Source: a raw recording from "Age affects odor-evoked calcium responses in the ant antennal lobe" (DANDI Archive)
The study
The authors image calcium in the antennal lobe of living clonal raider ants (Ooceraea biroi) given general odorants, alarm pheromones or solvent, to ask whether odour coding differs between young, nurse-like ants (about two weeks old) and older, forager-like ants (about two months old).

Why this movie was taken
It is one of many recordings, a solvent control: an 18-day-old worker given paraffin oil alone, triggered from 2.4 to 7.4 s. GCaMP6s in Orco-positive olfactory sensory neurons reports calcium in their axons in the glomeruli. Right antennal lobe, two-photon; up is lateral, right anterior (the picture may be rotated or mirrored). Top row: mean of 4 planes 25-70 µm deep; bottom: 4 planes 85-130 µm deep; glomeruli outside these are missed. Left: fluorescence, contrast set separately per row. Right: dF/F against the first 3 volumes (dark grey no change, brighter a rise, black a fall). 40 volumes, 1.21 s apart, 0-47.18 s; 0.385 µm per pixel. Planes were aligned in x and y only: depth shifts can give flicker or lobe-wide mottling, and bleaching slow dimming. Not chosen for what it shows; it may be uneventful.

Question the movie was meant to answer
Does glomerular calcium signal change around the solvent stimulus and, if so, where and when, and can it be told from movement or bleaching?

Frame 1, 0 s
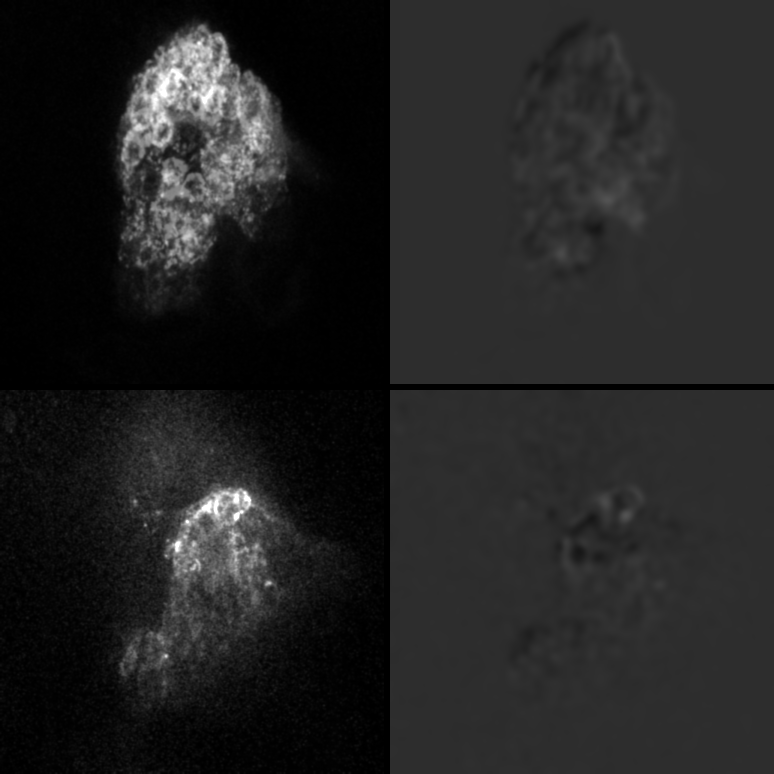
Olfactory sensory neurons in the antenna send their axons into this antennal lobe, where they form spherical synaptic glomeruli. Each neuron typically expresses one odorant receptor together with the co-receptor Orco, and in insects axons sharing a receptor generally converge on the same glomerulus. An odorant opens the receptor channels and raises firing. Spikes then admit calcium at the terminals, driving transmitter release onto projection neurons and local interneurons. GCaMP6s reports that presynaptic calcium, so an odour should appear as a rise confined to whole glomeruli. Paraffin oil alone tests whether solvent, or the airflow change of delivery, excites any of them.

The lobe is now at rest, 2.4 s before the trigger. In the shallow planes the axons outline tightly packed glomeruli as rings, probably because terminals concentrate in the rind and unlabelled dendrites fill the core. Deeper, labelled rims cap a dimmer, fibrous region. This resting fluorescence reflects indicator level as well as calcium, so bright glomeruli need not be more active.

dF/F is close to zero, partly because this volume belongs to its own baseline. Faint rises in the medial part of the shallow lobe lie beside falls, which fits slight tissue movement better than firing, though spontaneous activity remains possible.

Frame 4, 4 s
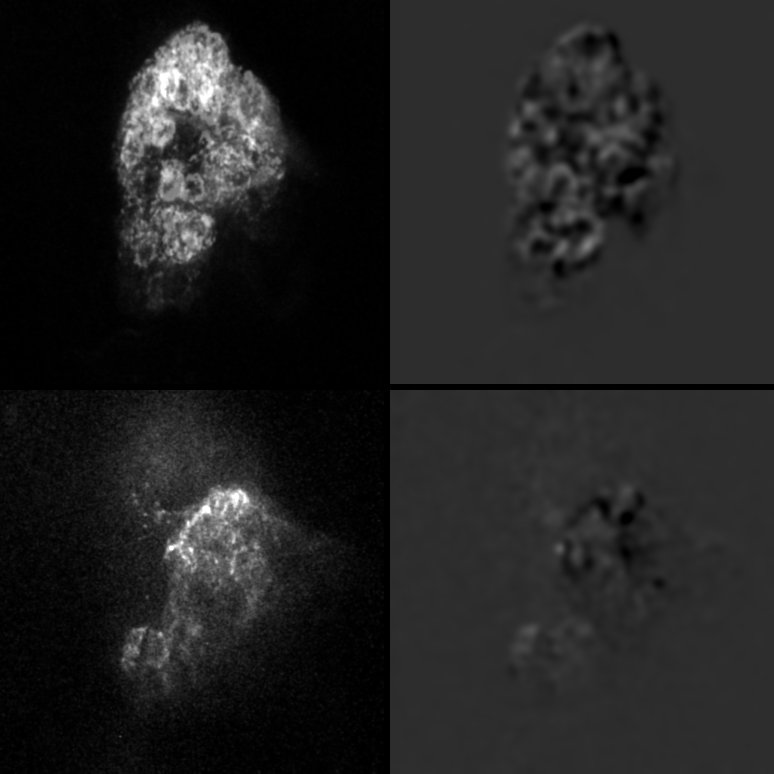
The lobe has probably shifted or tilted in depth. No glomerulus shows a convincing calcium response, although the solvent was triggered about 1.2 s ago. Rises and falls now interlock across the whole shallow lobe, often as paired arcs along glomerular rims, whereas axons sharing a receptor would be expected to brighten together within one glomerulus. The anatomy changes too: the medial glomeruli become more sharply outlined while the anteromedial flank fades. In the deeper planes, a posteromedial cluster emerges as the anterolateral rim weakens. Such opposite changes suggest that the planes now cut different tissue. Presynaptic inhibition could lower terminal calcium, but would not redraw glomerular outlines.

The anteromedial loss was already visible at 2.4 s, as the trigger began, so solvent is unlikely to have started it. Muscle contraction or haemolymph pumping may have moved the brain, and airflow could have added to this. One central glomerulus changes from ring-like to filled, probably because its terminal-rich cap is now sampled, although a small response could be hidden here.

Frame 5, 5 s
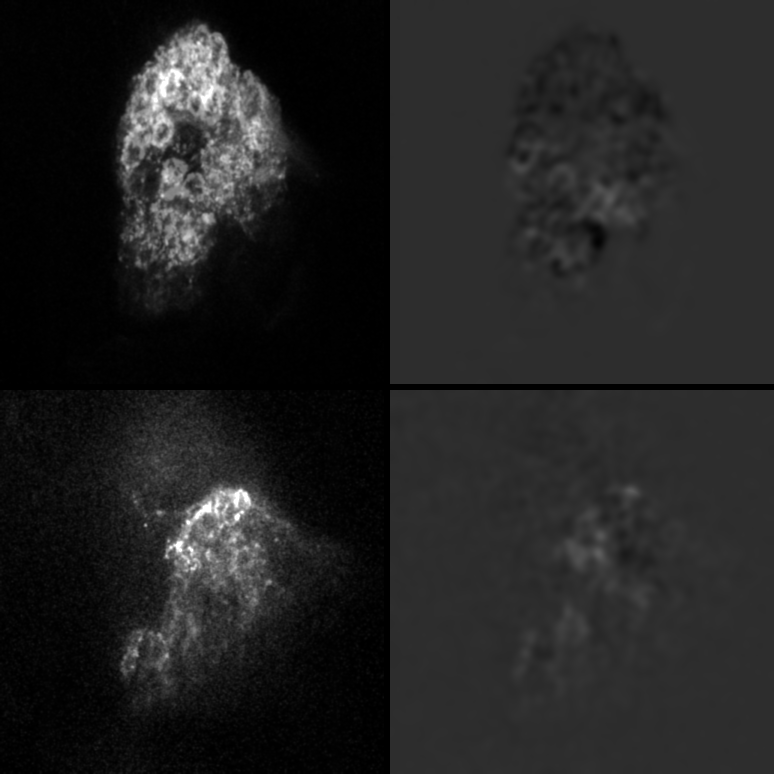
The lobe has largely settled back toward its resting position while the solvent is still on, which strengthens the case that the earlier mosaic came from movement. Rises and falls fade together across the shallow lobe within one volume. GCaMP6s signals usually decay over about a second or more, and calcium decay would not explain why the falls recover too. The anatomy reverts as well: the medial glomeruli lose their sharp outlines, and the filled central glomerulus dims back toward a ring, making a hidden response there less likely.

The return is incomplete. The anteromedial flank, strongly reduced before, now shows a modest rise, directly beside a dark fall at the anterior edge of the medial glomeruli. That pairing fits a displaced boundary better than firing, although a weak local response cannot be excluded. Deeper, faint rises spread through the central terminals and fibrous region. The most compact, about as wide as a glomerulus and lying beside the posteromedial cluster, is some 8% above baseline. It was already about 4% up at 2.4 s, before solvent could have acted, so slow displacement is likely, though axonal calcium may add to it. A true response should persist in a fixed glomerulus through later volumes.

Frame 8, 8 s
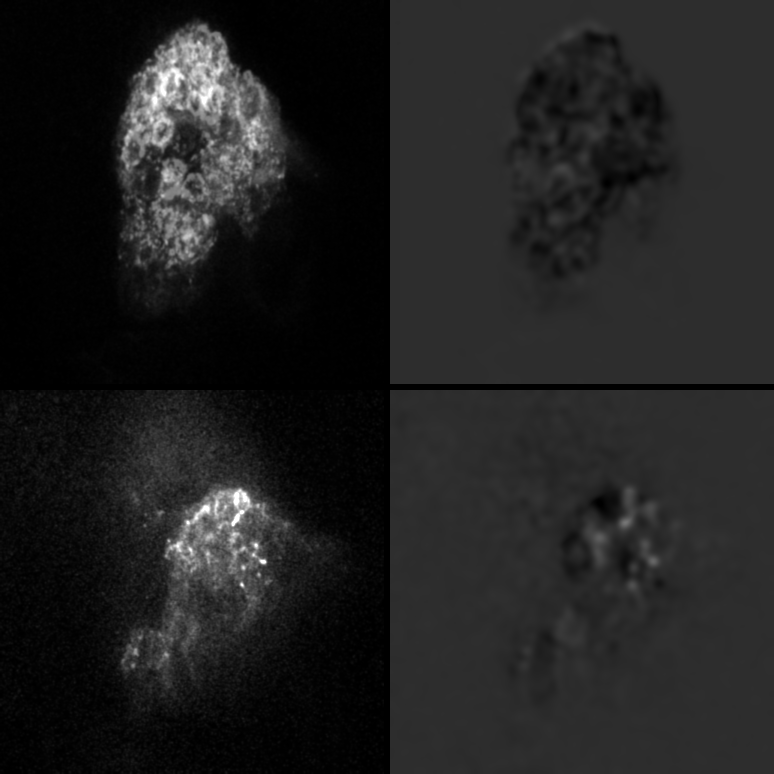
The lobe appears to be moving slowly into a different position rather than answering the solvent. The modest anteromedial rise fails the persistence test: by 6 s it has gone, with the trigger still on, and that flank stays dark through 8 s, about a second after offset. Axons elsewhere in the shallow lobe also dim, but unevenly, with falls tracing rims and edges. Bleaching may contribute, though alone it should dim the lobe more smoothly and would not reverse a local rise. Lower spontaneous firing or presynaptic inhibition cannot be excluded.

In the deeper planes, bright puncta appear along the anterior side of the central terminals at 6 s and remain at 8 s, beside a brightening core. They are probably varicosities or axon bundles brought into the sampled depth, because dark falls interlock with them and the lateral rim and posteromedial cluster weaken. The patch beside that cluster, about 10 µm across, is the nearest thing here to a whole-glomerulus rise. It holds about 8% at 6 s and fades to 3% by 8 s. Its timing overlaps the solvent, but it began rising by 2.4 s and the surrounding deep anatomy shifts with it. A small calcium signal is possible there, and displacement is more likely.

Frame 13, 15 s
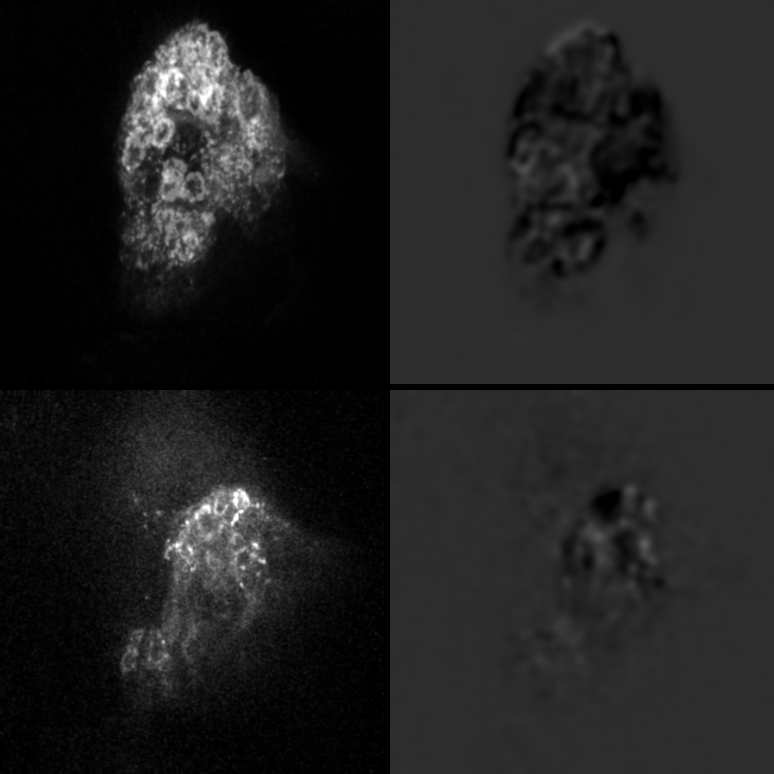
The lobe keeps shifting between positions after the solvent has ended, and its terminals still show no convincing odour-type response. At 10 s, about 2 s after offset, the mosaic of 4 s returns closely: the anteromedial flank is dark, rises and falls interlock through the medial glomeruli, and the deep posteromedial cluster is clearer. Its recurrence without solvent points to repeated tissue movement, perhaps from muscle or haemolymph pumping, though spontaneous activity could contribute.

The flank rebounds to a slight rise beside a narrow fall at 11 s, then darkens again from 12 s and most widely at 15 s. Bleaching cannot produce that rebound. At 15 s the pattern again resembles 10 s, with medial rings edged by falls, but the falls are broader and the central ring that looked filled at 4 s stays open.

The deep puncta and adjacent lateral-rim fall persist through the 11 s rebound, so part of the displacement there is probably lasting. The brightest punctum loses more than half its rise by 12 s, and the patch beside the posteromedial cluster fades from about 5% to 2% between 10 and 15 s. Such slow fading could be decaying calcium in a few axons or a gradual change of depth.

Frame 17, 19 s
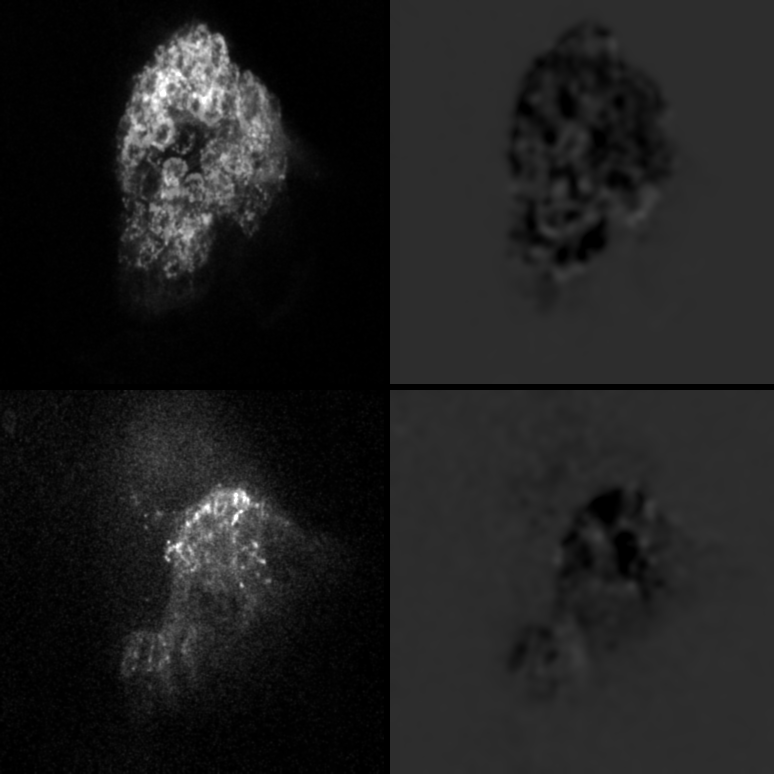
The lobe probably steps through two more positions, while its axon terminals show no convincing odour-type response. By 16 s the mosaic of 15 s has collapsed, and the anteromedial flank again brightens beside a dark fall at the anterior edge of the medial glomeruli, as it did at 5 s. This pairing holds at 17 s. Its return about 9 s after solvent offset suggests a resting position that the tissue revisits rather than a stimulus-linked calcium signal.

At 18 s the lobe shifts again and largely stays there at 19 s, in a different arrangement from 15 s. Falls spread through the medial glomeruli beside a thin rise at their medial margin, one central ring is reduced to an arc, and the flank's rise shrinks to its edge. Deeper, the central terminals darken and the anterior puncta's rises weaken, arguing against steadily sustained varicosity calcium. Bleaching may deepen these falls but would not redraw rings, although reduced spontaneous firing remains possible.

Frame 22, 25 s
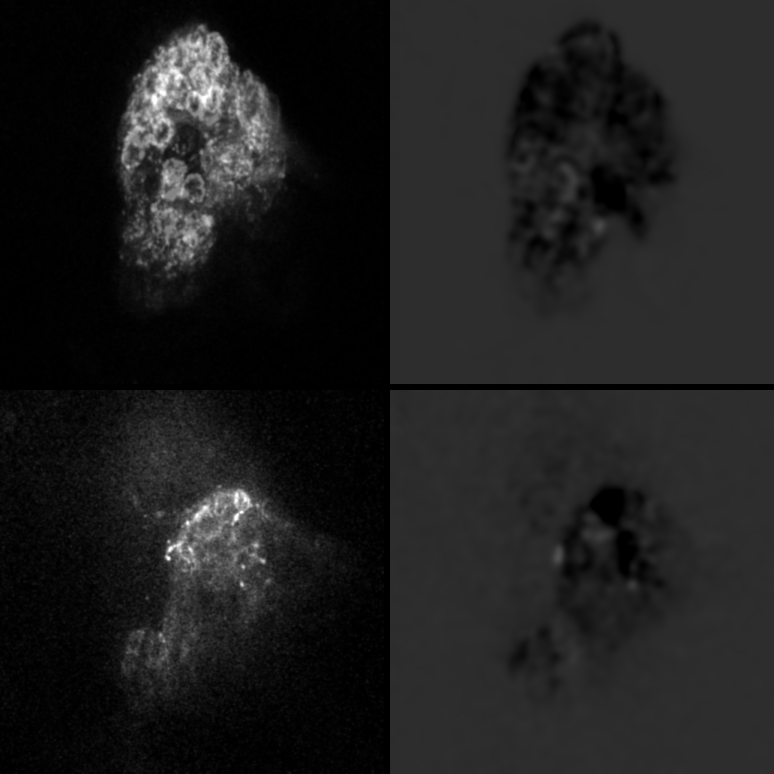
The lobe keeps rocking between recurring positions, well after the solvent has ended, and its olfactory axons show no convincing calcium response. By 21 s the anteromedial flank has swung from a slight rise to a deep fall, while the falls in the medial glomeruli ease. At 22 s both regions are dark. The flank then recovers, and by 24 s the lobe again resembles its 19 s arrangement, with medial falls beside a thin rise at their margin. One volume later this reverses to something close to 21 s.

The anatomy changes with the signal: the central glomerulus cut to an arc at 19 s is a closed ring at 25 s, which fits a new depth better than firing. Inhibition could lower calcium in the flank, but would not redraw a ring.

In the deeper planes, the falls at the lateral rim and within the anterior central terminals persist throughout, probably from lasting displacement, with bleaching or reduced spontaneous activity possible contributors.

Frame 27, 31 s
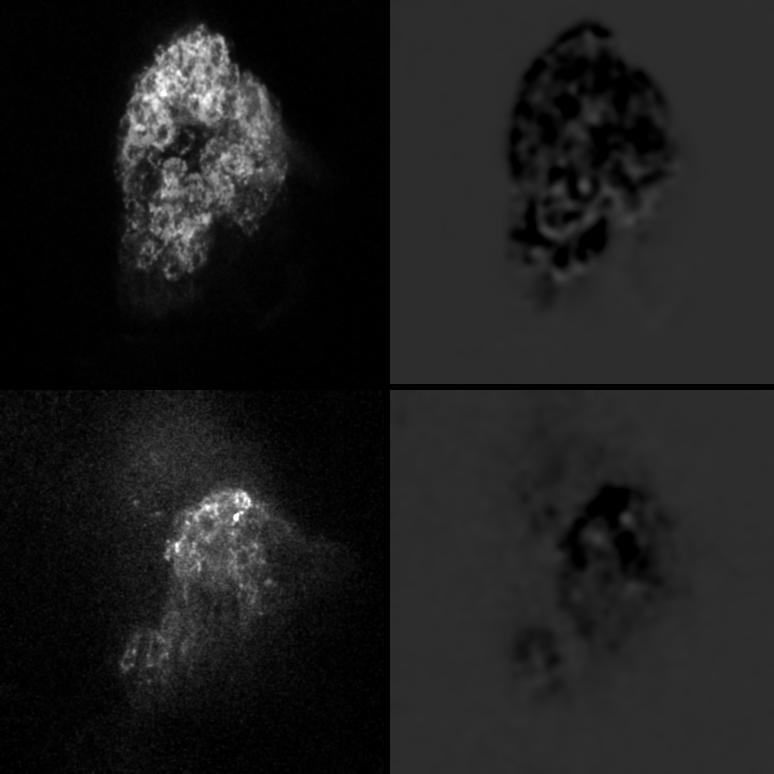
The lobe keeps rocking, and its olfactory axons still give no convincing calcium response more than 20 s after solvent offset. Falls deepen through the medial glomeruli by 27 s, and at 28 s the anteromedial flank gains a rise along its edge. Much of the shallow mosaic eases at 29 s, the flank drops sharply at 30 s, and at 31 s the 28 s pattern returns, with a thin rise at the medial margin. Bleaching may add a slow decline, but cannot explain these reversals.

The central glomerulus closed into a ring at 25 s is again broken and blurred, while small rings sharpen medially and tissue reappears in the flank. These joint changes fit recurring depth or tilt shifts better than firing.

Deeper, the lateral-rim fall persists and falls spread to the posterior side of the central terminals, where puncta have dimmed. Displacement probably dominates, although reduced spontaneous firing or bleaching could contribute.

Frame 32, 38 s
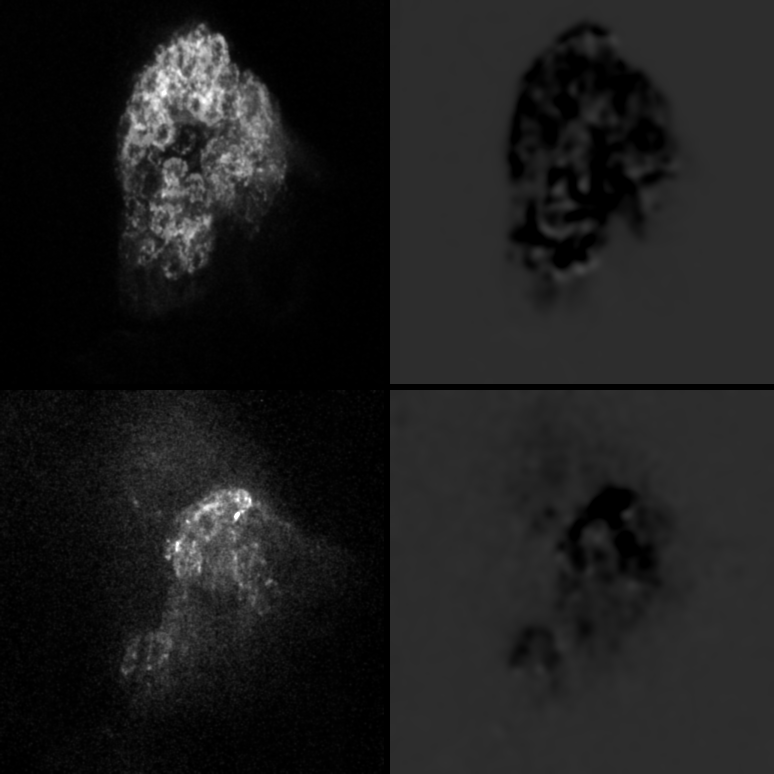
The lobe probably swings farthest from its resting position and then rocks over a narrower range, while its olfactory axons show no odour-type calcium response about 30 s after solvent offset. At 34 s rises and falls interlock more strongly than at any time since 4 s, and a central glomerulus breaks into fragments. By 38 s only an incomplete arch of it has reassembled. The anteromedial flank loses its edge rise by 33 s, partly recovers by 35 s, and is dark again at 36 and 38 s. Elsewhere the arrangement mostly holds, with falls through the medial glomeruli and a thin rise at their medial margin. Firing could not break up a glomerular outline in this way, so a change of depth or tilt fits better.

Deeper, the sites of the anterior puncta now lie well below baseline, the posteromedial cluster is about 10% below, and the lateral rim's fall persists. Beneath the rocking, the mean shallow signal has sunk fairly steadily to about 17% below baseline. A smooth loss shared by the whole lobe fits bleaching, though lower spontaneous firing could contribute.

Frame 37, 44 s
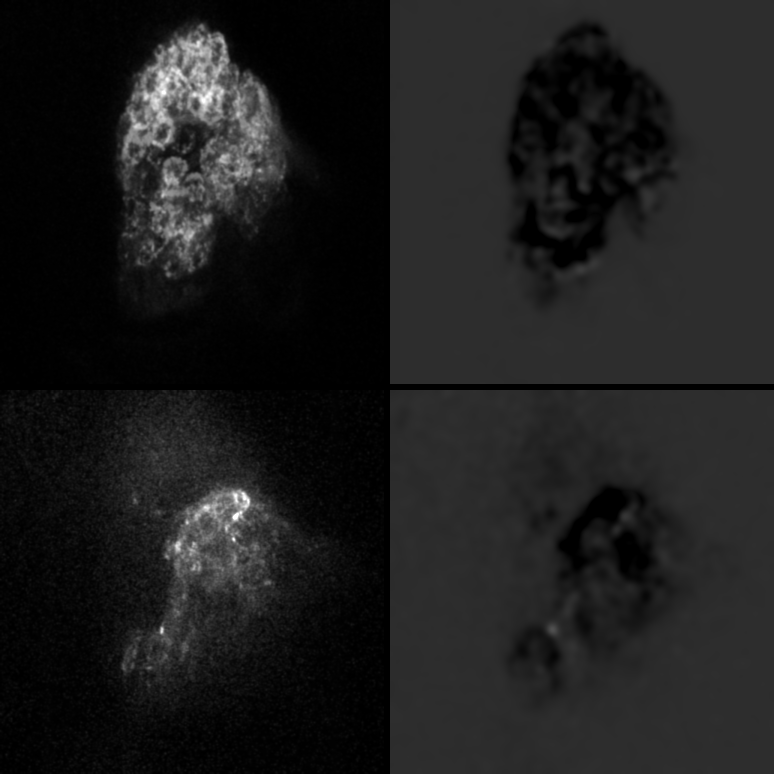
The lobe keeps rocking about a displaced position, and its olfactory axons give no odour-type response about 36 s after solvent offset. The anteromedial flank recovers to a slight rise along its edge by 39 s, rises again at 41 s, and is dark by 42 s. The broken central glomerulus is still fragmentary at 40 s, forms a clearer arch at 41 s and remains an arch at 44 s although the flank has darkened. Calcium could fall in that flank, but an outline that reassembles fits changing depth or tilt better.

In the deeper planes, a small spot appears beside the posteromedial cluster by 41 s and stays through 44 s. A strand joining the cluster to the central terminals also becomes clearer, so this is probably an axon bundle or varicosity brought into the sampled depth. Its persistence leaves local spontaneous calcium possible, but the cluster itself stays below baseline.

The medial and lateral-rim falls hold, so lasting displacement still cannot be separated from bleaching or lower spontaneous firing.

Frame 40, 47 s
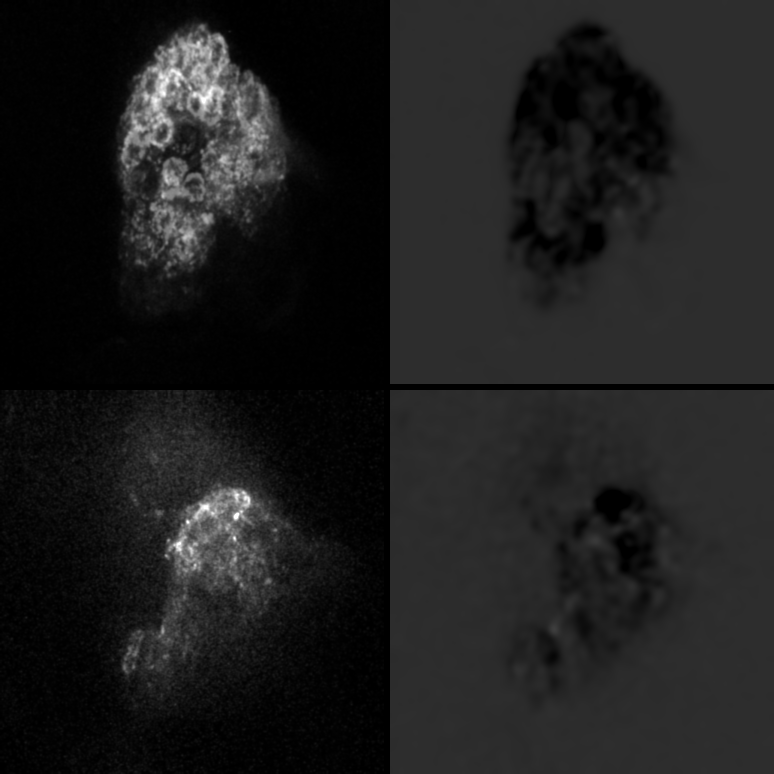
The lobe makes further displacements as the recording ends, and its olfactory axons still show no odour-type calcium response. At 45 s a deep fall beside the anteromedial flank accompanies closure of the central arch into a ring. Both largely reverse at 46 s, when the thin medial-margin rise returns. At 47 s that rise disappears, the medial glomeruli lose their ring outlines and the ring closes again, this time with the flank lighter. The ring therefore closes with the flank either dark or light, so the lobe probably tilts as well as shifting in depth.

Deeper, the posterior part of the lateral-rim fall largely recovers and the small spot fades while the posteromedial cluster moves toward baseline. Bleaching would not recover, so displacement explains much of that fall, though recovered spontaneous firing could contribute.

Across the movie, no whole glomerulus responds convincingly around the solvent. The weak, compact deep rise beside the posteromedial cluster at 5-6 s comes nearest, but it began too early. Movement dominates the fast changes and could hide small responses. The smooth lobe-wide loss, about 17% in the shallow planes, has levelled off and is probably largely bleaching.

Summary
Olfactory sensory neurons carry odour information from the antenna to glomeruli, where spikes admit calcium and drive transmitter release. Axons sharing a receptor generally converge, so an odour should brighten whole glomeruli. Here, Orco-positive axons outline shallow glomeruli as rings and form a rim, central terminals and a posteromedial cluster deeper down.

The lobe mainly moved; its axons gave no convincing odour-type response. At 2.4 s, as the trigger began, the anteromedial flank was already dimmer. At 4 s rises and falls interlocked as glomerular outlines changed, and by 5 s much of this had reversed. A weak, compact deep rise beside the posteromedial cluster peaked at about 8% at 5-6 s and faded by about 15 s. Deep puncta emerged at 6-8 s beside dark falls. The 4 s mosaic returned closely at 10 s, after solvent offset, and a related one at 15 s. From 18 s the lobe rocked around displaced positions, farthest from rest at 34 s, with a central glomerulus alternating between ring, arch and fragments. The mean shallow signal sank to about 17% below baseline and levelled off. At 47 s the shallow anatomy again resembled rest.

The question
The movie answers partly. GCaMP6s signal changes around the solvent, notably at 4, 5 and 8 s, but no whole glomerulus shows a convincing, sustained rise. Changes begin by 2.4 s, pair rises with falls, redraw anatomy and recur at 10 s without solvent, so movement best explains most of them. By contrast, 3-hexanone given to the same ant brightened whole deep glomeruli within about 2.5 s of the trigger, and held tissue at the site of the weak deep rise some 60-80% above baseline for many seconds. A response of that kind would have been obvious here. The least certain cases are that deep rise and the puncta at 6-8 s: displacement is likely, but local calcium remains possible. Bleaching cannot produce the rebounds, but it probably explains much of the smooth loss, since two solvent recordings from other ants lost 11-14% of their mean shallow signal. Reduced firing may add to it. A strong, widespread response is unlikely; a small, brief or unsampled one cannot be excluded.

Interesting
1. The lobe revisits similar arrangements (4 and 10 s; 21 and 25 s; 24 and 28 s). The jump at 4 s follows the trigger by one volume, and another ant given solvent shows a comparable jump at 4 s that also recurs later. Muscle contractions or haemolymph pumping could move the lobe, and airflow might provoke some movements. Confidence is moderate for recurrence, low for cause. Filming muscles and antennae during faster volumetric imaging, with a calcium-insensitive label and trials without airflow, would test this.

2. Many shallow glomeruli have bright rims and dim cores (0 and 47 s), and a dim central area contains only sparse puncta. Sensory terminals may occupy the rind; the dim area could hold tracts, unlabelled dendrites or Orco-negative glomeruli. Confidence is high for the pattern, low for its composition. Synaptic, projection-neuron and Orco staining could distinguish these.

3. A glomerulus-sized deep patch beside the posteromedial cluster rose weakly around the solvent, in tissue that responds strongly to 3-hexanone. It could be a slight response to solvent, airflow or residual odour, but it began by 2.4 s and coincides with a shift of the deep anatomy. Confidence in a physiological cause is low. Repeated solvent and no-stimulus trials with a reference fluorophore would show whether it is locked to delivery.

